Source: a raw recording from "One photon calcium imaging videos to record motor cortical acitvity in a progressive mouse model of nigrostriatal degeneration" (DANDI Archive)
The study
The authors image primary motor cortex (M1) over several ages in freely moving MitoPark mice, which progressively lose nigrostriatal dopamine neurons, and in controls, during a reach-to-grasp task. They ask how M1 activity and skilled movement relate to declining striatal dopamine.

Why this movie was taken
It is one of many sessions in the collection, here control mouse ncb2061 at the 16-week age point; the excerpt was not chosen for its content. AAV CaMKII-GCaMP6f was injected in M1 contralateral to the dominant paw; GCaMP6f brightens as calcium rises when a neuron fires. Cells are listed as layer 5 corticospinal. A head-mounted one-photon microscope views M1 from the side through a prism GRIN lens, at 20 Hz. Left: fluorescence with out-of-focus glow; any vessels look dark. Right: same field, dF/F minus its 25 px blur (removes field-wide changes), zeroed at each pixel's 25th percentile, -0.6% (black) to +7.2% (white); vessel edges can show with motion or width changes. Seven raw frames are averaged per frame (about 0.35 s), blurring fast events. The clip covers 0 to 59.45 s of a longer session. No motion or bleaching correction; no scale, reach times or behaviour video; orientation may be rotated or mirrored.

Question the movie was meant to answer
Which M1 cells change in calcium during the session, when and where, and is any activity shared between cells?

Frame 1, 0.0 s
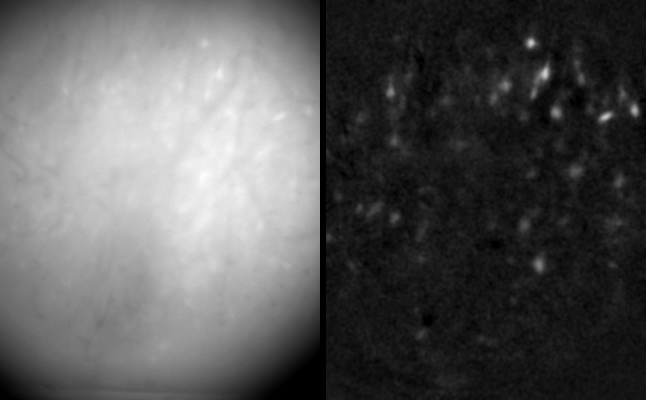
The system is the output circuitry of motor cortex: excitatory M1 neurons, listed as layer 5 corticospinal cells, whose axons carry commands to the spinal cord for skilled reaching and grasping. Each normally integrates cortical and thalamic input along an apical dendrite that climbs toward the surface. When it fires, voltage-gated channels admit calcium, which GCaMP6f reports as a rise lasting longer than the spikes themselves. Dopamine from the midbrain tunes this circuit, directly and through basal ganglia loops; this control mouse should have that supply intact, giving a reference for the MitoPark animals. The session asks which cells fire, when, and whether together.

A sparse subset is already above its own low-activity level as the clip opens. Compact, soma-sized signals are scattered across the field, and the strongest gather toward one end, where some are drawn out into streaks. Because the prism views cortex side-on, these streaks are probably dendrites or somata with proximal dendrites, though vessel edges or motion could contribute. In raw fluorescence most of these cells barely stand out from the glow of out-of-focus tissue. One frame cannot separate a fresh burst from a decaying transient, and co-elevation here does not yet show shared drive.

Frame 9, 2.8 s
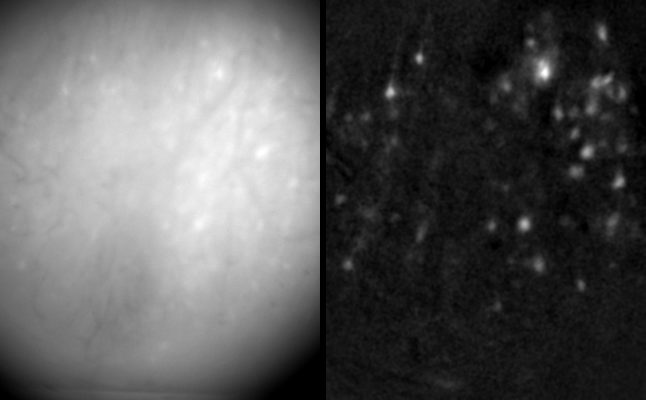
A new set of M1 neurons fires while the opening set falls quiet. The streaked and elongated cells active at the start fade over about 1 to 2 s, so they were probably late in their transients, with calcium being cleared and GCaMP6f unbinding. A neighbouring cell peaks in between. Then, between 1.7 and 2.4 s, several separate cells rise within the same fraction of a second, mostly in a cluster on one flank but also deeper in the field and on the opposite side, and many strengthen by 2.8 s. The strongest lies where the first streak was, perhaps the same cell firing again. Some also brighten as compact spots in raw fluorescence, which favours calcium over motion.

This near-synchrony suggests shared input, perhaps thalamic or premotor drive around a movement, but one episode cannot establish it. Fine processes now extend from two active somata toward the end with the strongest signals, supporting the apical-dendrite reading.

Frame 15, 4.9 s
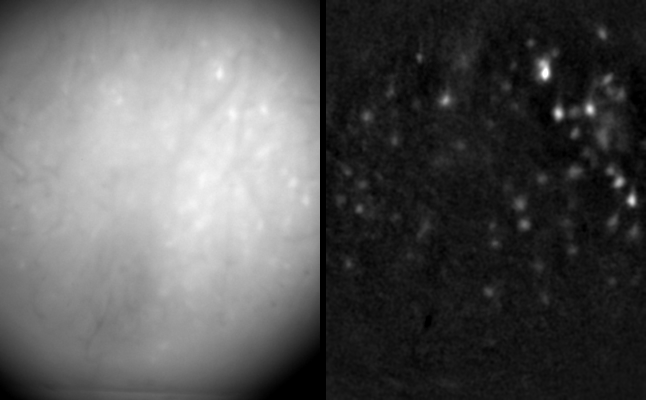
The group of M1 neurons that rose together keeps recruiting until about 4 s, then splits up, with activity passing between cells while a few keep firing. New members join on both flanks and in the middle by 3.5 to 3.8 s, and the number of active cells falls again by 4.9 s. The strongest cell stays high throughout, and two neighbours in the flank cluster climb until about 4.2 to 4.5 s, then ease only slightly. GCaMP6f usually decays within about a second of the last spikes, so these cells are probably still firing. Others drop out: one cluster cell fades by about 3.5 s, and the two cells whose processes were visible dim over 1 to 2 s.

Recruitment is staggered. Along the flank, one cell peaks near 3.5 s, an adjacent one strengthens by 3.8 s, and a third rises from 4.2 to 4.5 s as the first declines. A separate cell toward the middle appears at 3.5 s and peaks soon after. Shared input may have started the episode, but each cell's own input and recurrent connections probably set its duration. Successive phases of a movement could do this, as could independent firing. Short processes on the two sustained cells point the same way as before, again fitting apical dendrites.

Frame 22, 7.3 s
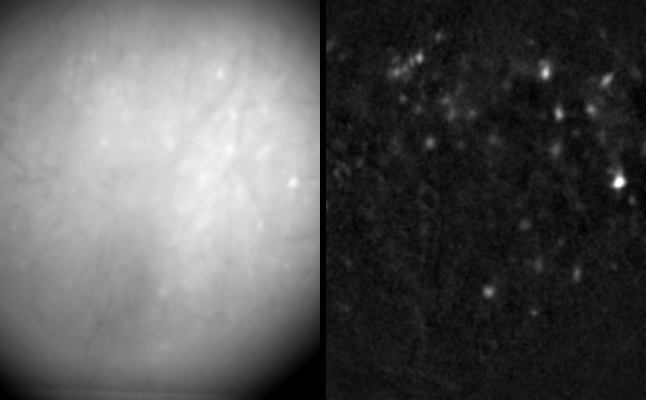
The broad episode winds down, and firing passes to fewer M1 neurons, some on the opposite flank. Through 5.6 s most cells dim together over about 1 s, as expected when firing drops and calcium is cleared. The strongest cell and its two sustained neighbours decline more slowly, the strongest falling to about half by 7.0 s, so their firing probably tapers. At 7.3 s the strongest and one of those neighbours turn upward again, which suggests a fresh burst rather than one long response.

By 6.3 s a small group on the opposite flank is active, along with a cell below it that peaks by 6.6 s and then fades. One flank cell climbs from 6.6 to 7.3 s into the brightest signal, also clear in raw fluorescence, while its neighbour falls silent. These adjacent cells therefore do not simply share one drive. A deeper cell fades, then returns at 7.0 s, suggesting a second burst.

The beaded line at 7.3 s could be a dendrite or adjacent cells, but faint rippling nearby leaves motion possible.

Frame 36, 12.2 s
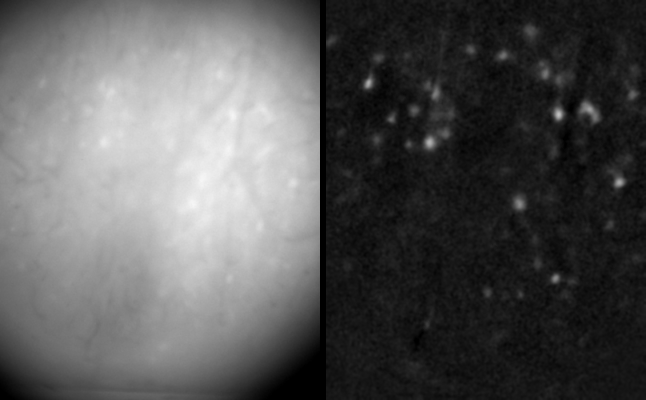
M1 activity moves through two further, partly shared episodes. As the brightest flank cell fades after 8.0 s, a flank neighbour builds over about 3 s, and a mid-field cell and a deeper one, faint at 9.1 s, strengthen by 9.8 s. All three are strong at 10.5 s, then decline. Their slow rise suggests repeated spiking that adds calcium faster than it is cleared, and their overlap allows common input without proving it. Another deep cell, active since 7.3 s, fades as they peak, so drive is not uniform.

At 10.5 s the mid-field cell shows a thin process pointing the same way as earlier ones, strengthening the apical-dendrite reading. The beaded line resolved into compact spots by 8.0 s, also visible in raw fluorescence, which favours adjacent cells over motion.

Between 11.5 and 12.2 s, several cells on the opposite flank brighten together, including one seen at 7.3 s. This looks like a second local recruitment, perhaps from shared input; dark streaks elsewhere probably reflect vessels or motion.

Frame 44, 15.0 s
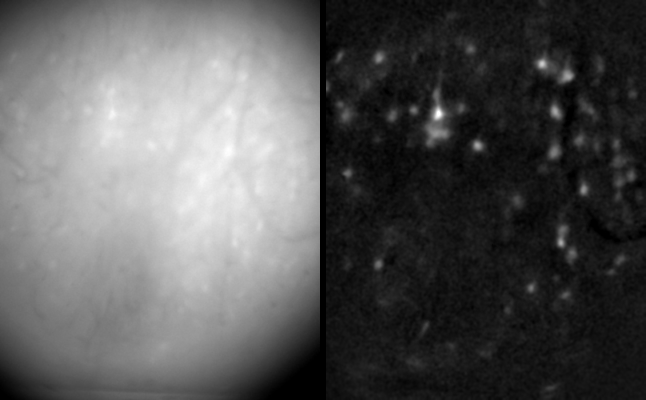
M1 activity passes from cell to cell within a tight column, then recruits a more scattered group. By 12.6 s the upper cell of the column is bright, with a long thin process running the same way as earlier ones, the clearest support yet for apical dendrites. As it dims, one lower neighbour falls while the one beside it peaks near 13.3 s. A cell between them then climbs from about 13.6 s to become the brightest by 15.0 s, also visible in raw fluorescence. Such staggered timing between close neighbours suggests individually weighted inputs or local recurrent excitation, though overlapping cells in one-photon light may mix.

The mid-field cell decays slowly, while a neighbour briefly joins it. Between 14.0 and 14.7 s, several separated cells switch on, including one beside the column and a deeper pair, consistent with shared drive. A long curved band on one flank darkens gradually over the same time while the tissue barely shifts. It is probably a vessel that widens and absorbs more light, so weaker signals beside it are less certain.

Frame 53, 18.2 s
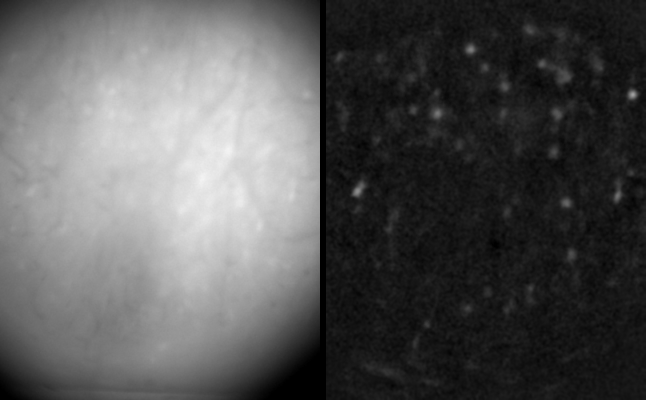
The broad M1 episode winds down, and a few widely separated neurons fire as it ends. The brightest column cell holds to 15.4 s, then weakens over about 3 s, its process fading too. That is slower than GCaMP6f clearance alone would usually take, so firing probably tapers rather than stops. The signal just below it declines in parallel, so this may be shared input or mixed light.

Between 16.1 and 16.8 s, cells near opposite edges of the field switch on. Both are strong by 17.1 s and visible in raw fluorescence; a third, near the end where processes point, peaks around the same time. Overlap across such distances hints at shared drive, but chance remains possible. In the mid-field pair, one cell fades as its neighbour outlasts it, again showing separate control.

The dark bands vanish by 16.8 s while several flank cells persist, favouring calcium there; spots that faded with the bands remain suspect. By 18.2 s most cells are quieter, suggesting that common excitatory drive has fallen.

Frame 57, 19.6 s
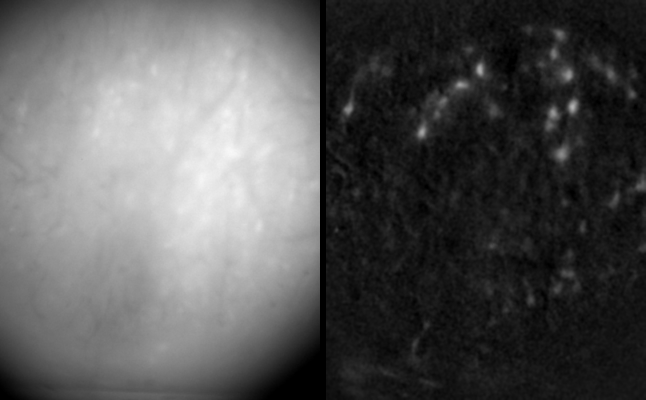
A new M1 ensemble switches on as the last one dies away. The neurons near opposite edges of the field fade, and a deep cell flashes alone at 18.5 s, then dims. By 18.9 s, several cells in the flank cluster, others along an arc in the mid-upper field, and one at the opposite edge are rising, separated by much of the field but within about a third of a second. That favours shared excitatory input over a wave passing between neighbours. The edge cell peaks first and dims by 19.6 s, while the flank and arc cells keep building, probably through continued spiking.

The edge cell's long process curves toward the same end as earlier ones, again fitting an apical dendrite. The arc is probably a row of cells, though a vessel edge could contribute.

Dark streaks and rippling also appear at 18.9 s as the tissue shifts by about a tenth of a soma. It stays displaced to 19.6 s while the edge cell dims and others brighten, favouring calcium for the strong cells. Unlike the recruitment near 14 s, this one coincides with a real tissue movement, so the mouse may be changing posture or starting to move.

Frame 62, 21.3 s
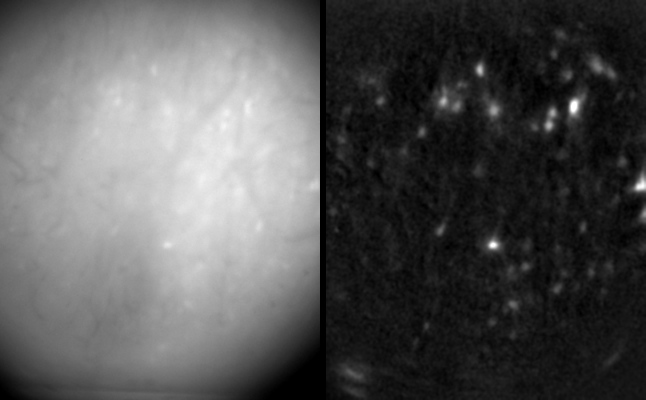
The M1 ensemble turns over without shrinking, as some flank and arc cells fade and deeper cells join, and more of its members fire strongly. In the flank cluster, one cell climbs from 19.6 s to its peak around 21 s and stays bright, while a pair beside it peaks near 20.3 to 20.6 s, then weakens. Cells above and below fade, so any shared drive that started the episode no longer sets who keeps firing. The arc breaks into separate spots with different time courses although the tissue stays equally displaced, which supports a row of cells over a vessel edge.

Farther from the end where processes point, one cell rises from barely visible at 19.9 s to strong by 21.0 s, probably through repeated spiking. Its thin process points the usual way, as does that of a second cell appearing by 20.6 to 21.0 s, again fitting apical dendrites. A cell at the field edge brightens sharply at 21.0 s. It and the first deep cell stand out in raw fluorescence, favouring calcium. Their staggered onsets suggest successive recruitment, perhaps during a later movement phase, rather than one common trigger.

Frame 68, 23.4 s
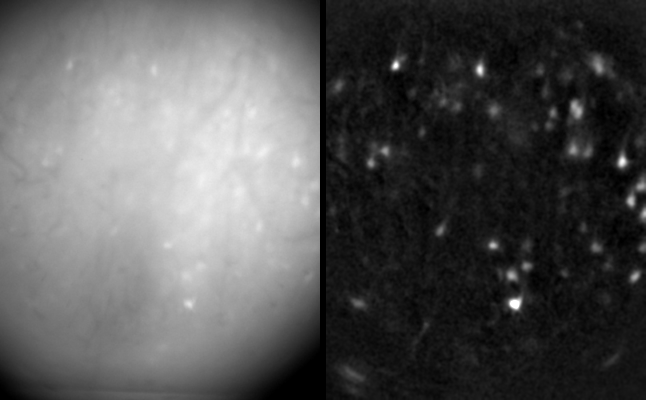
M1 firing shifts from the fading flank ensemble to a deeper group and several scattered cells, recruited over about 2 s rather than all at once. The first strong deep cell slowly declines while another, farther from the end where processes point, builds from faint at 21.3 s to the brightest by 23.1 to 23.4 s, also clear in raw fluorescence. Such a climb suggests repeated spiking. A cell just above it switches on by 22.4 s and another nearby joins by 23.4 s, so local excitation or shared input is possible, though overlapping light may contribute.

Two cells near opposite sides of the field both start by 21.7 s. One holds to 23.4 s, while the other fades by 23.1 s as a neighbour appears, so a shared trigger would not fix duration. Near 22.4 to 22.7 s, a pair below the flank cluster appears and the second deep cell brightens again, its long process again fitting an apical dendrite. This suggests partial sharing within a staggered sequence, without showing what drives it.

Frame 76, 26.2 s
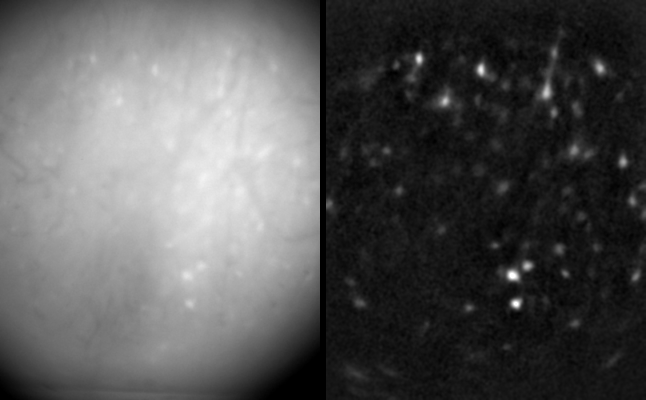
M1 activity reaches its highest level so far while its membership keeps changing. The brightest deep cell peaks near 23.8 s and then falls steadily to about half by 26.2 s, clearest in raw fluorescence because the activity display saturates; its firing is therefore tapering. The cell just above it climbs by 24.5 to 24.8 s, dips near 25.6 s, then brightens again by 26.2 s with its neighbour, nearly matching the fading cell. This fits renewed bursts with partly shared drive, although nearby light may mix.

Nearer the end where processes point, several separated cells switch on between 23.8 and 24.5 s as one strong cell there fades. The flank pair peaks around 24.5 to 24.8 s and then declines with the edge group. Weaker mid-field cells flicker on near 25 s, so recruitment stays staggered.

Between 25.2 and 25.9 s another cell turns on together with a long process, the straightest apical-dendrite candidate so far and consistent with spikes bringing calcium into the dendrite. A bright spot on its path was already active at 24.5 s, so that part is probably another cell.

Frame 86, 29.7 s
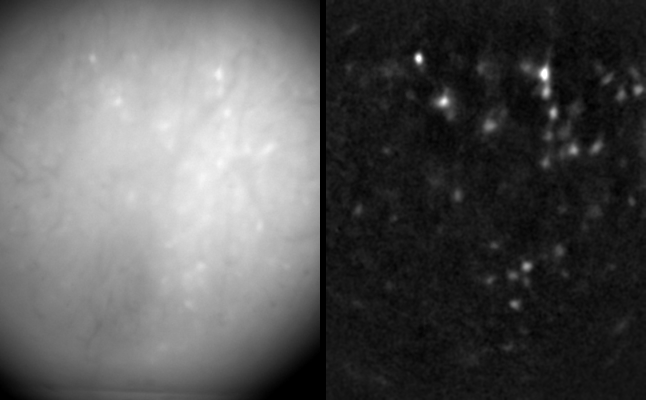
M1 firing moves from the deep trio toward neurons nearer the end where processes point, although one of the trio fires again. Two of its members decline side by side over about 3 s, to well under half, so their firing tapers together. The third fades with them until 27.6 s, then brightens again at 28.0 to 28.4 s and at 29.4 s, becoming the strongest of the three, so close neighbours that had overlapped now part. Meanwhile, the cell with the straight process strengthens by 26.9 to 27.3 s, as does a spot beside its soma. Its process then fades from 28.0 s, and a compact spot on that path climbs to become brighter than the soma by 29.7 s. That separate timing, with a clear raw signal, supports the earlier reading of another cell rather than dendrite.

A row of signals running across the process direction appears by 26.9 s and weakens by 29.0 s, consistent with shared input to neighbours, though a nearby vessel or tissue motion could contribute. Between 29.0 and 29.7 s, several cells below the process-bearing soma brighten along with a distant flank cell that had faded, suggesting renewed common drive. A slight focus shift could also sharpen them together.

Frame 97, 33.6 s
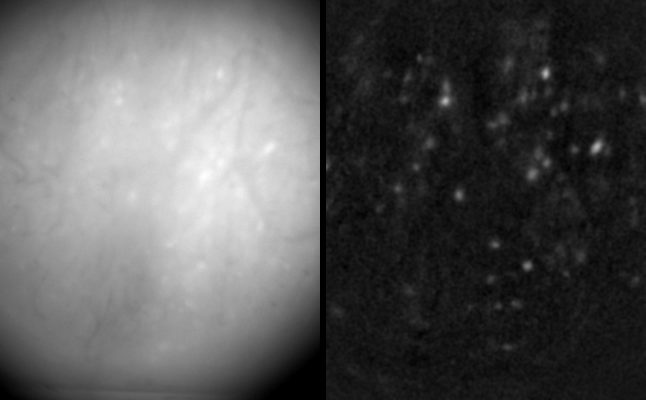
The M1 ensemble near the end where processes point winds down, while other cells take over one at a time. Its strongest cell stays high to about 31.5 s, then weakens, whereas a neighbour on the opposite flank fades sooner, so firing does not end together. Below the strongest cell, the chain of compact signals dims at different times and its lowest member brightens by 32.2 s, which supports separate cells over one dendrite or a uniform focus shift.

A flank cell climbs from 29.7 to 31.1 s and stays active, probably through repeated spiking. A mid-field cell, faint at 30.4 s, peaks near 32.2 s with a thin process heading the usual way, again fitting an apical dendrite. Deep neighbours peak near 31 s, and another appears by 32.2 s. This suggests partly overlapping inputs with individual timing.

By 33.6 s established cells are weaker, and faint new spots emerge beside dark, vessel-like bands; motion or refocusing may explain some of them.

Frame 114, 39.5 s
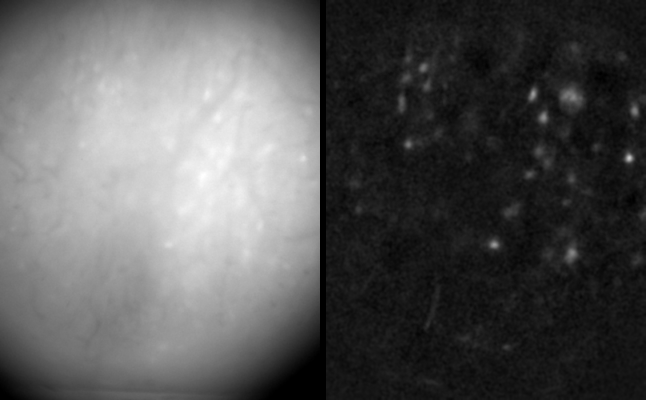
M1 falls into a brief lull, then recruits a new, partly shared ensemble. By 34.6 s most cells are dim, including several faint spots from 33.6 s, so common excitatory drive has probably dropped. Cells on opposite flanks then rise by 35.7 s and strengthen together by 36.4 s: a pair on one side and, on the other, the lowest cell of the chain, which had gone quiet and now becomes brightest, clearly in raw fluorescence too. That distance favours shared input over local spread.

The chain cell weakens by 37.4 s while its upper neighbour stays strong, again showing individual control. By 38.5 s both fade and a deep cell flares, with a faint process pointing the usual way, then dims. Edge and other deep cells are active by 39.5 s.

The broad, soft signal persisting from 37.4 s is probably an out-of-focus neuron or overlapping cells. A thin curved line strengthening deep by 39.5 s has no clear soma and lies near a dark vessel, so vessel movement competes with a neurite.

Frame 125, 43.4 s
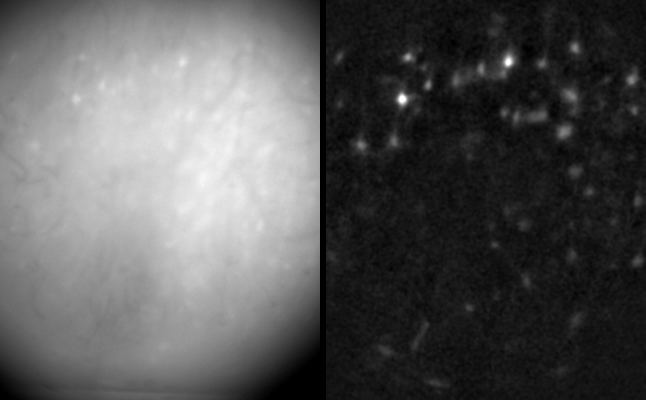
A tight group of four M1 neurons on one flank fires nearly together, then a new recruitment begins as the group quiets. All four are faint at 39.5 s and bright by 40.2 s, two with thin processes running the usual way, so shared input or local excitation is likely. Durations differ: one fades by 40.9 s, while the others taper until 42.7 s. The lowest then flares to become brightest at 43.4 s as its neighbours stay weak, a renewed burst that is probably its own. Meanwhile a mid-upper cell builds over about 3 s, probably through repeated spiking, and both stand out in raw fluorescence. Deeper cells are active only briefly, around 41 s.

At 43.4 s two rows across the process direction are present with separate flank cells, after only faint traces at 43.0 s. Neighbours sharing input could explain this, and the tissue is nearly still, though a focus or vessel change remains possible. The deep curved line had faded by 40.9 s, part of its path darkening at 40.2 s, and the next stretch of the same path brightens by 43.4 s. Changes in both directions along a vessel favour a change in its width or position over a neurite.

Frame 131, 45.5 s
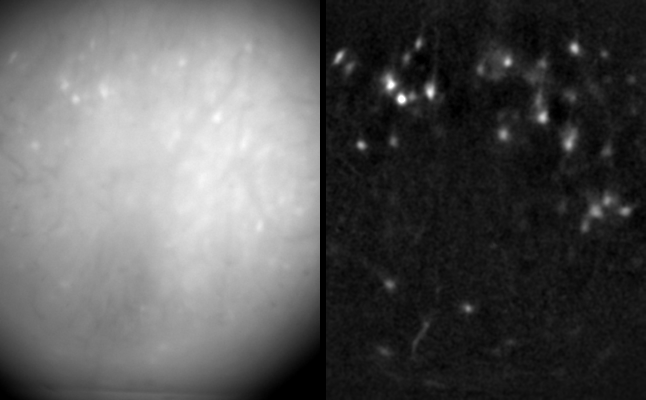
M1 builds the recruitment that began at 43.4 s into a broad, staggered ensemble on both flanks. The flank cell that flared peaks near 44.4 s and eases by about a quarter in raw fluorescence by 45.5 s, so it is probably still firing at a lower rate. The cell farther down that flank peaks near 44.4 s with a thin process and then weakens. Beside the flaring cell, one neighbour climbs from 44.4 s and another from 44.8 s, the latter with a process running the usual way; an edge pair joins by 45.1 s. Across the field, a cell below a process-like streak builds over about 1 s, and a deeper cluster rises gradually from 44.1 s. This overlap across distance suggests shared input, while the spread of onsets suggests individual thresholds or local excitation.

Several newly bright cells also stand out in raw fluorescence, favouring calcium. In contrast, the lower row dissolves by 44.1 s, so a brief focus or vessel change may have contributed there. The upper row gives way to a soft glow around the fading mid-upper cell, probably out-of-focus neurons. The deep curved line lengthens near 44.8 to 45.1 s, joining the two stretches seen separately before. It follows a dark vessel in raw fluorescence and had darkened in part at 40.2 s, so it is probably a vessel, not a neurite.

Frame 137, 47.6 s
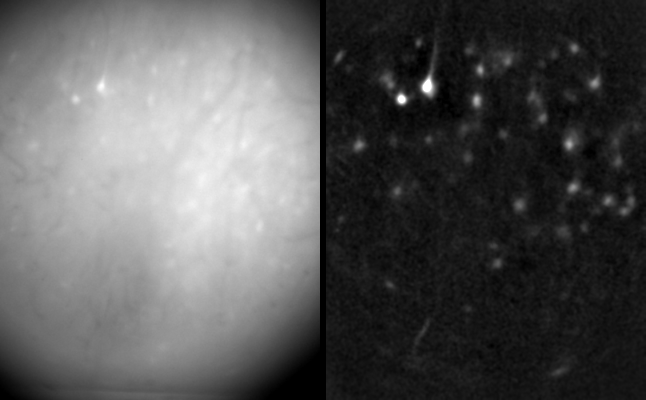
The M1 ensemble reaches a peak near 46.2 to 46.5 s and then thins, while one flank neuron fires hard enough to fill both its soma and its long process with calcium. That cell climbs from 45.8 s, is very bright by 46.5 s and is still gaining in raw fluorescence at 47.6 s. Its soma tapers into the process, visible even in raw fluorescence, making this the clearest apical dendrite so far. Back-propagating spikes probably carry the calcium signal outward. In layer 5 cells of visual cortex, slow firing fades along this path whereas high-frequency bursts or strong apical input do not [PMC6974354], so either could be at work.

The cell that flared at 43.4 s bursts again beside it, peaking near 46.5 s, but the neighbour on its other side fades, so sustained firing is selective. Across the field, the chain cell and then the edge cluster weaken. Two mid-field cells, lined up along the dendrite direction, strengthen by 46.2 s, and scattered deeper cells peak near 46.2 to 46.9 s, again suggesting partly shared input.

Rippling at 46.5 to 46.9 s signals motion, so the fainter spots are less certain. By 47.6 s two more cells rise on the opposite flank, after the rippling has eased, which favours real firing.

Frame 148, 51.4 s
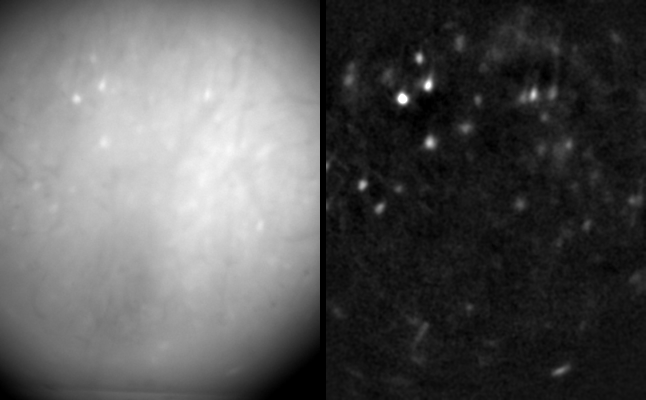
The broad M1 ensemble dissolves and a new recruitment begins, while two adjacent flank neurons bridge the change in different ways. The cell with the clear apical dendrite peaks near 48.3 s and then falls to about half by 51.4 s in raw fluorescence, its dendrite fading with it as expected if fewer spikes invade the process. Its neighbour also sags, to about half its earlier peak by 49.7 to 50.4 s, but then fires again and is the brightest cell by 51.4 s, so even this pair is controlled separately.

Across the opposite flank most cells decline. In the middle, a soft-edged cell, probably slightly out of focus, and a deeper compact cell rise by 49.0 s and fade after 50.0 s. The cell above them dims, then returns at 49.7 s, suggesting a second burst.

From 50.7 s, two separated cells switch on, and by 51.4 s others join, including a row of three with faint processes running the usual way. Several stand out in raw fluorescence, favouring firing and suggesting shared input, though a tissue shift at 51.1 s makes fainter members less certain. The deep curved line blurs near rippling at 49.7 s and then returns, so motion or focus, rather than calcium, may explain its changes.

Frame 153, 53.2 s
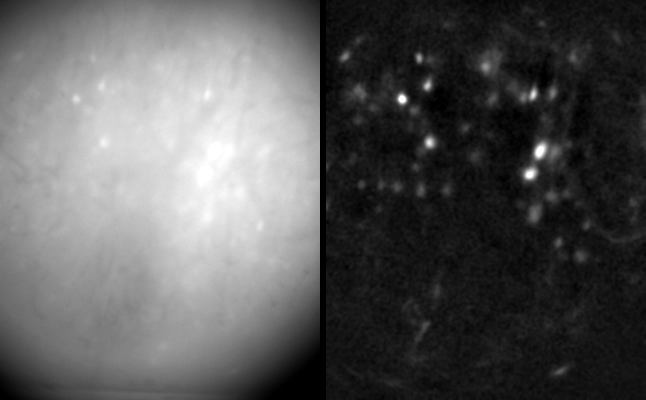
M1 now recruits a strong ensemble on the opposite flank while the earlier flank neurons taper. Below the row of three process-bearing cells, one neuron switches on at 51.8 s and climbs to 53.2 s. The cell just beneath it starts about 0.3 s later and becomes nearly as bright. These are the same two cells that rose together near 36.4 s, so their repeated pairing suggests a shared input or a connection between them. Both stand out in raw fluorescence, and their steady climb suggests repeated spiking. A softer neighbour that brightened with the first weakens after 52.5 s, so whatever recruits the group does not fix how long each cell fires. The row of three peaks near 52.1 to 52.5 s, then eases.

The cell with the clear apical dendrite dims gradually, while its brighter neighbour stays active, probably still firing. Farther down that flank, one of a fading pair and other weak spots form a row as new members appear one by one until 53.2 s. That suggests separate cells, though motion may contribute.

A long curved line emerges below the new group at 52.1 s, partly fading by 53.2 s. It follows the course of the band that darkened near 15 s, so it is probably the same vessel, now narrower or moved, and not a neurite.

